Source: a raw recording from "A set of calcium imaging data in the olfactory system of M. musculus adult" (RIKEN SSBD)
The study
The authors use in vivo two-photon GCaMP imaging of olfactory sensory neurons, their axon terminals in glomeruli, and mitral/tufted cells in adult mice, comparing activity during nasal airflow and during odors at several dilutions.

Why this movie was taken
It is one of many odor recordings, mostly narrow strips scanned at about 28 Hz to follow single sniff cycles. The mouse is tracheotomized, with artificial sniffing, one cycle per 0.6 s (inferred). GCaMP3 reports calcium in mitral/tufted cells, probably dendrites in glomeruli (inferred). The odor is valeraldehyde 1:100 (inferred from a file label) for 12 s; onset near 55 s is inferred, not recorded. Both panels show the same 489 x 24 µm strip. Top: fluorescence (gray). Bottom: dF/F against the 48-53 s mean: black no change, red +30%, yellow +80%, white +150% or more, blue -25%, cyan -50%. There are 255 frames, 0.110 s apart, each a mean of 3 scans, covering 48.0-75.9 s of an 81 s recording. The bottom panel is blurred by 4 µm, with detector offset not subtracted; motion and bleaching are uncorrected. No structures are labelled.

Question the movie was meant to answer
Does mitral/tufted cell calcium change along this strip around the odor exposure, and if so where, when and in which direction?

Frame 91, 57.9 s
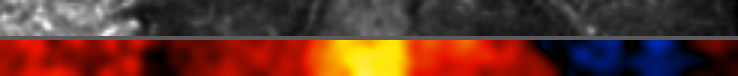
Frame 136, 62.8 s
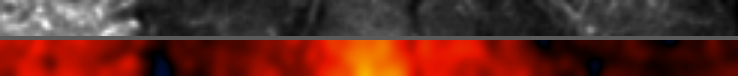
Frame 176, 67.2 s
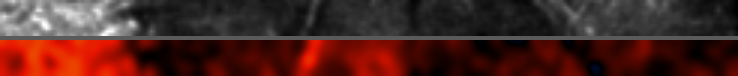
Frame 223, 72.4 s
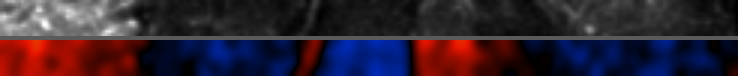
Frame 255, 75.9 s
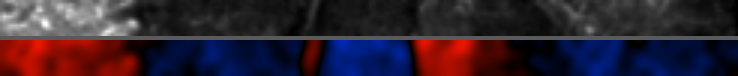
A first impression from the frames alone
Two glomerular units strengthen after the inferred odor end, one above its late-odor peaks. Frames and notes: near 67.6-67.7 s both units dip (dense tuft to about 4%, gap side to about -5%). They then rebuild to sniff-locked peaks near 50% and 40%, still about 35% at 75.9 s. The dense tuft's late-odor peak was only about 36%. The dip makes simple lingering calcium unlikely, because drive has to return. Inference: a vapor tail may reach more sensitive receptors, or falling odor may relieve receptor antagonism, sensory-neuron block or lateral inhibition. A mucosal metabolite of the aldehyde may also activate them: nasal enzymes can convert aldehydes to acids or alcohols, and a product could take several sniffs to build up. That would make this a second, chemically different stimulus.

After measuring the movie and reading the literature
Some glomeruli fire again after the odor ends
In four of four recordings of one spot in a mouse's smell center, two regions briefly lost activity after a strong 12-second odor and then regained it, pulsing with each sniff until the movie ended about eight seconds later, while the strongest responder stayed below its resting level; the cause was not tested.

What caused this could not be tested: there is no nostril odor measurement, no blank switch and no other dilution. What is seen is two units in one field, in four trials.

When the odor stops, the glomeruli part ways. The middle one, among the strongest responders, falls 11-16% below rest and stays there (4 of 4). The dense tuft and the gap-side part of the right-hand neighbor lose activity briefly, then regain it, pulsing with each 0.6 s sniff, peaking 2.3-4.7 s after odor end and still above rest eight seconds later (4 of 4). The spatial pattern repeats closely (r 0.96-0.99). Duplicated frames, saturation and in-plane drift do not explain it, nor can averaging three scans or blurring create a seconds-long regrowth. Focus was not measurable.

Three details of the first reading need care. The tuft's dip to 4% is a sniff trough; its cycle average falls only from 0.25 to 0.175. The full dip belongs to the gap-side unit, in 3 of 4 trials. The tuft exceeds its late-odor mean in 4 of 4 trials, the gap-side unit in 2 of 4.

Drive does have to return: calcium decay cannot produce a rise after a minimum. What supplies it is open. I measured sniff phase. Rebound pulses come later than late-odor pulses (tuft 98-114 ms, gap side 80-98 ms), but the weakly responding right region shifts 69-79 ms too, so most of the delay is not specific to these units. A further slow drift depends on an estimated sniff frequency. Resting fluorescence climbs by over a third across trials 6-9 in both units and not in the middle one, but it also climbs in the thin process and, by 24%, in a left region that does not rebound. Carry-over is therefore suggestive only.

I favour falling residual odor acting on units emerging from adaptation or inhibition (about 40%). A circuit OFF response is close behind (30%); the nearest paper opened, PMC13066794, shows long post-odor activity in mouse mitral/tufted glomeruli with odor offset verified. The metabolite idea is chemically reasonable, but metabolite responses are described as weakly sniff-modulated and building within the first inhalations, unlike this rebound; about 8%. Relief from block or antagonism (12%) and valve, airflow or focus effects (10%) remain.

The source text could not be reached, so whether the authors plot this is unknown. What is left as new is modest: within single units, a dip followed by sniff-locked regrowth after an aldehyde, in one field.

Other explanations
(1) Circuit OFF response or release of lateral inhibition, about 30%. For: post-odor activity in mouse mitral/tufted glomeruli with PID-verified offset; middle undershoots while the gap side rises. Against: both units were excited during odor, not below baseline, and the gap side first dips.
(2) Relief of sensory-neuron block or receptor antagonism, about 12%. Untested; needs sensory-terminal imaging.
(3) Mucosal metabolite, about 8%. For: aldehydes are converted in rodent nose and metabolite responses are delayed. Against: modelled metabolite builds over the first few inhalations and modulates weakly; here modulation relative to mean equals late odor (gap 0.112/0.29 against 0.126/0.34, trial 9) and regrowth starts only after offset. The phase delay is mostly shared with the weakly responding region.
(4) Valve or airflow change, or focus shift, about 10%. For: the right region rises slightly too (peaks 0.05-0.11) and phase changes strip-wide; no blank. Against: focal, opposite-sign pattern; gap-side sniff modulation about 0.11 against 0.025-0.05 before odor.
Simple lingering calcium is excluded as the whole account, because both units rise again after a minimum in 4 of 4 trials.

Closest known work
Nearest: PMC13066794 (opened). Same: mouse mitral/tufted glomerular calcium, post-odor activation beside suppression, long persistence. Differs: awake natural breathing, 5 s of other odors, population analysis. Left as new: within-unit dip then sniff-locked regrowth in units excited during odor, and its sniff phase; not found in the passages read.
PMC13684750, preprint (opened): nasal metabolism of esters/aldehydes gives delayed, weakly modulated responses. Differs: during odor, no rebound.
PMC8059884 (opened): glutamate onto mitral/tufted dendrites; prolonged increases returning slowly after odor; concentration-dependent adaptation and facilitation. Differs: no post-odor regrowth in passages read.
PMC3578271 (opened): transient OFF responses in juxtaglomerular cell bodies.
PMC6397952 (opened): concentration-change responses; 46 of 49 follow the sign of change.
PMC8369031 (opened): adaptation review; no such rebound in passages read.
PMC7335155 (opened): mixture antagonism, not offset.

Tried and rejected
Frame duplication, saturation and in-plane drift as causes (first attempt failed on a library option). Axial focus not measurable.
Averaging or display: each frame averages 3 scans (about 5.5 frames per sniff), with a 4 µm blur. These can shrink sniff amplitude and mix neighbors, but cannot make a seconds-long dip and regrowth. Spill from the middle's undershoot does not explain the gap-side dip: the middle is still falling then. Unsubtracted detector offset scales dF/F differently between regions, so sizes across units are not compared. The movie stops at 75.9 of 81 s, so the rebound's end is unseen.
Unequal baseline as the source of the tuft excess: rejected; its display-linearised intensity is also higher after odor, 0.535-0.547 against 0.471-0.498, 4 of 4. For the gap side that measure is higher in only 1 of 4.
Tuft 'deep collapse': rejected, a sniff trough. Rebound proportional to late response: rejected outside the tuft. Carry-over confined to rebounding units: rejected. A phase delay specific to rebounding units: mostly rejected.

